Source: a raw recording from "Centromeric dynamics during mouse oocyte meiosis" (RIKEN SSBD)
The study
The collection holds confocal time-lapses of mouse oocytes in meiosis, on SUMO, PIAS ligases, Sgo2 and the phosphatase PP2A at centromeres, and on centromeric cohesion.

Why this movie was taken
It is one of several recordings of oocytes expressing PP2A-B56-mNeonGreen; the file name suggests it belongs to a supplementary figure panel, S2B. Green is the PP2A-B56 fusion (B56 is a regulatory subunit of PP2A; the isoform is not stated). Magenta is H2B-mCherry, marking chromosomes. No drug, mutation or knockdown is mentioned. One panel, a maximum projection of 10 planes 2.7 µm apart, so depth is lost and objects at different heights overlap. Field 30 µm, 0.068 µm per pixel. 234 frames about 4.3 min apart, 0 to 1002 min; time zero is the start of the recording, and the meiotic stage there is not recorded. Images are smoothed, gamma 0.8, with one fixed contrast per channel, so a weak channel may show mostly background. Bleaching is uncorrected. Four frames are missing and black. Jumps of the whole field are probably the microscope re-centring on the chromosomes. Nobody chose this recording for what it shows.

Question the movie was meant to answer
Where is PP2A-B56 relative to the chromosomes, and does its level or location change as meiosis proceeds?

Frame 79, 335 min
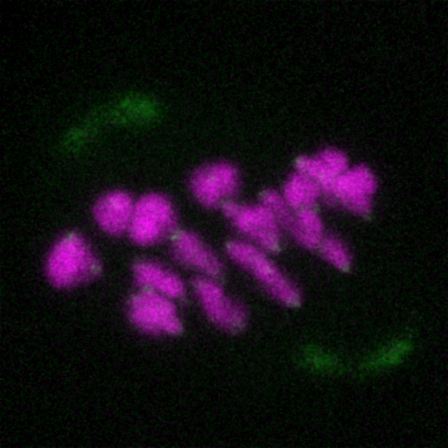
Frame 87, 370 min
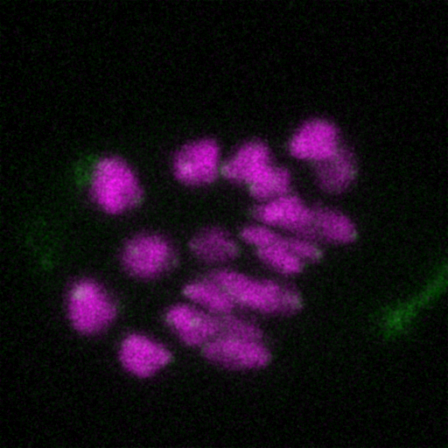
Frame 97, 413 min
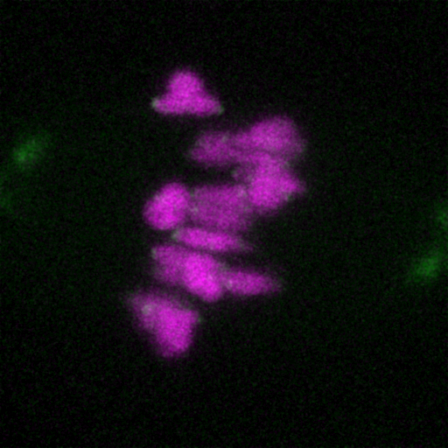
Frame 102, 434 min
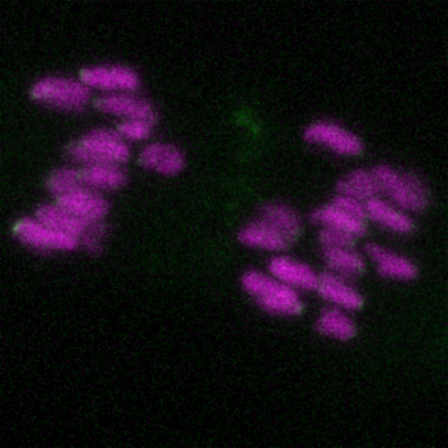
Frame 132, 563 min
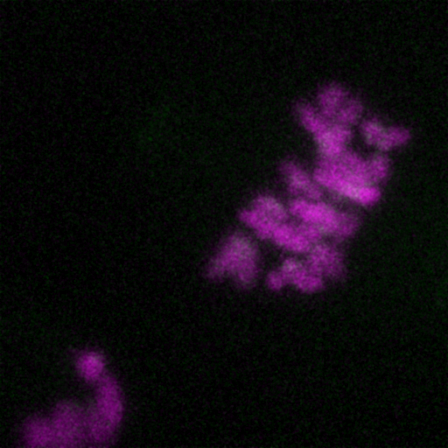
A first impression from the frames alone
PP2A-B56 floods the late meiosis I central spindle and presumed midbody, far above any chromosomal level. Seen: bright foci form a layer between the parting sets at 439-447 min and gather by 456 min into a body about 6-7 µm wide. It saturates the display, is still bright at 542 min, and has no counterpart elsewhere in the recording. Established: PP2A-B56 acts with KIF4A at the anaphase central spindle in somatic cells. Inference: the oocyte may concentrate this phosphatase to oppose Aurora B/C while an unusually asymmetric division completes. The background asks only about chromosomes, so this is the strongest unasked result. Overexpression could exaggerate it.

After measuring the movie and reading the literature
Phosphatase PP2A-B56 gathers at the oocyte midbody
In 4 of 4 mouse oocytes, within about 10 minutes of the chromosomes parting in the first egg-cell division, a tagged phosphatase subunit appears as dots midway between the two chromosome sets, and a very bright compact body, probably the midbody, then forms there.

What is untested comes first: there is no microtubule or midbody marker, no endogenous stain, no mNeonGreen-alone or docking-mutant control and no activity readout. This report is about where one fusion goes, in four oocytes that by file name share one date.

The first reader's observation stands. In metaphase I the fusion is faint at bivalent tips and in dim patches at the spindle ends. In the main movie the gap is almost empty at frame 102; the next frame holds 23 foci, and frame 105 holds 44, in a layer 10-12 µm across. By frame 107 they form one body, later 6-7 µm, which clips the display and is bright at 542 min, when it drifts out of view. Foci within 4-9 min of chromosome parting, then a compact body, recur in 4 of 4 oocytes, though L2 and L3 miss part of the change.

Integrated signal rises 2.8-4.4-fold after the best-framed layer in 3 of 4, but only 1.3-fold in L3. A simple simulation suggests that maximum projection understates a ball relative to a disc, so it should not create the rise; clipping and cropping still limit the figures. The body's weak red follows its green, as leakage of green or colour rendering would give, not leakage from H2B-mCherry.

Three points temper the claim. 'Far above any chromosomal level' holds against metaphase I (at least 3.1-fold, 4 of 4), but late meiosis II chromosomes reach 145-153 in three movies and 243 in L9 on a scale clipped at 255. The body is not constant: in L9 it loses about 65% of its signal between frames 120 and 134, partly perhaps by turning edge-on. Coexistence with an MII plate-like array is seen in only 2 of 4.

The best reading is that the fusion joins midzone bundles and is swept into the midbody, since MKLP1-GFP follows the same course in mouse oocytes. Trapping of an abundant fusion in a dense midbody is the main rival. Opposition to Aurora B/C, and any role in asymmetric division, are untested.

The behaviour is known in kind. Nearest is the worm oocyte, where both B56 orthologues sit on the anaphase I central spindle; the somatic KIF4A link is cited in a check, and a review proposes redirection to KIF4A in anaphase. Ten searches of open titles and abstracts found no mouse oocyte report. The probable source, Ding et al. 2018, could not be opened and may show it in Figure S2B. What is left as new is the mouse case and the lasting bright body: a reproducible extension, of moderate interest.

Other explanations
1. Non-specific trapping of an abundant fusion in a dense midbody (about 15%). For: oocyte midbodies are translationally active, the body is extremely bright. Against: separate foci come first, 4 of 4. The deciding test (mNeonGreen alone) cannot be run here.
2. Compaction of an existing dispersed pool without recruitment (under 10% as the whole story). For: only 1.3x gain in L3 after frame 103. Against: 2.8-4.4x in the other 3.
3. Projection artefact. A simulated disc of foci and a ball of equal total signal, 10 planes 2.7 µm apart, gave an apparent ball/disc ratio of 0.68 (face-on) and 0.89 (edge-on), so in this simple model maximum projection does not create the rise. The simulation assumes shapes and blur. Depth overlap can still make chromosomes seem inside the body.
4. Cross-talk, debris or splice (under 2%). The body does contain weak red that follows green (slope 0.13-0.21, intercept near 0; correlation 0.77-0.87 in chromosome-free frames). That is what green leaking into red, or colour rendering, would give; leakage from H2B-mCherry would need strong red. Recurs in 4 of 4.
5. Relocation of the faint polar green material (about 5%): no transit seen at 4.3-min sampling.

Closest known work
NEAREST: PMC7787666 (opened), C. elegans oocytes, meiosis I. GFP-tagged PP2A scaffold PAA-1 and both B56 orthologues (PPTR-1, PPTR-2) concentrate on the anaphase I central spindle, B56 through the BUB-1 LxxIxE motif. Same: oocyte, meiosis I, B56, central spindle. Differs: worm, holocentric; PAA-1 disappears by late anaphase I; no lasting midbody ball in the passages read. LEFT AS NEW: the same behaviour for a B56 fusion in mouse oocytes, and its passage into a bright body still present in early meiosis II.
PMC7108865 (opened): B56-KIF4A binding; cites Bastos et al. 2014 (not opened; search 29 did not return it) for the KIF4A-PP2A-B56 complex at the somatic anaphase central spindle.
PMC12357305 (opened): review proposing redirection of B56 to KIF4A at the central spindle in anaphase; its mammalian meiosis passages read place B56 at centromeres and kinetochores.
PMC10654508 (opened): mouse oocyte midbody, MKLP1-GFP on the midzone then a cap/ring. Same sequence; no PP2A in the passages returned.
PMC7072534 (opened): mouse oocyte PP2A-B56 review; no hit for midbody, midzone or central spindle.
PMC5432312 (opened): PP2A-B55alpha is diffuse after GVBD in mouse oocytes.
PMC5612927, PMC8629431, PMC12436617 (opened): passages returned link B56 or PP2A to centromeric cohesion only.

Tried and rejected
Red-to-green cross-talk, debris and splice. Compaction alone, rejected in 3 of 4 and left open in L3 after frame 103. Axial bias toward one set: seen in main only, sets cropped. Hollow shell: a dimmer centre only in some frames (main 125-126; the profile is flat or centre-bright in others). My earlier statements that decay could not be measured and that the body has simply 'little red' were wrong and are replaced: L9 fades in view, and the red follows green at slope 0.13-0.21. The edge-contact flag in checks never fired even for visibly cropped bodies, so it was not used. L3 frame 101 axial fit discarded (one set in view).

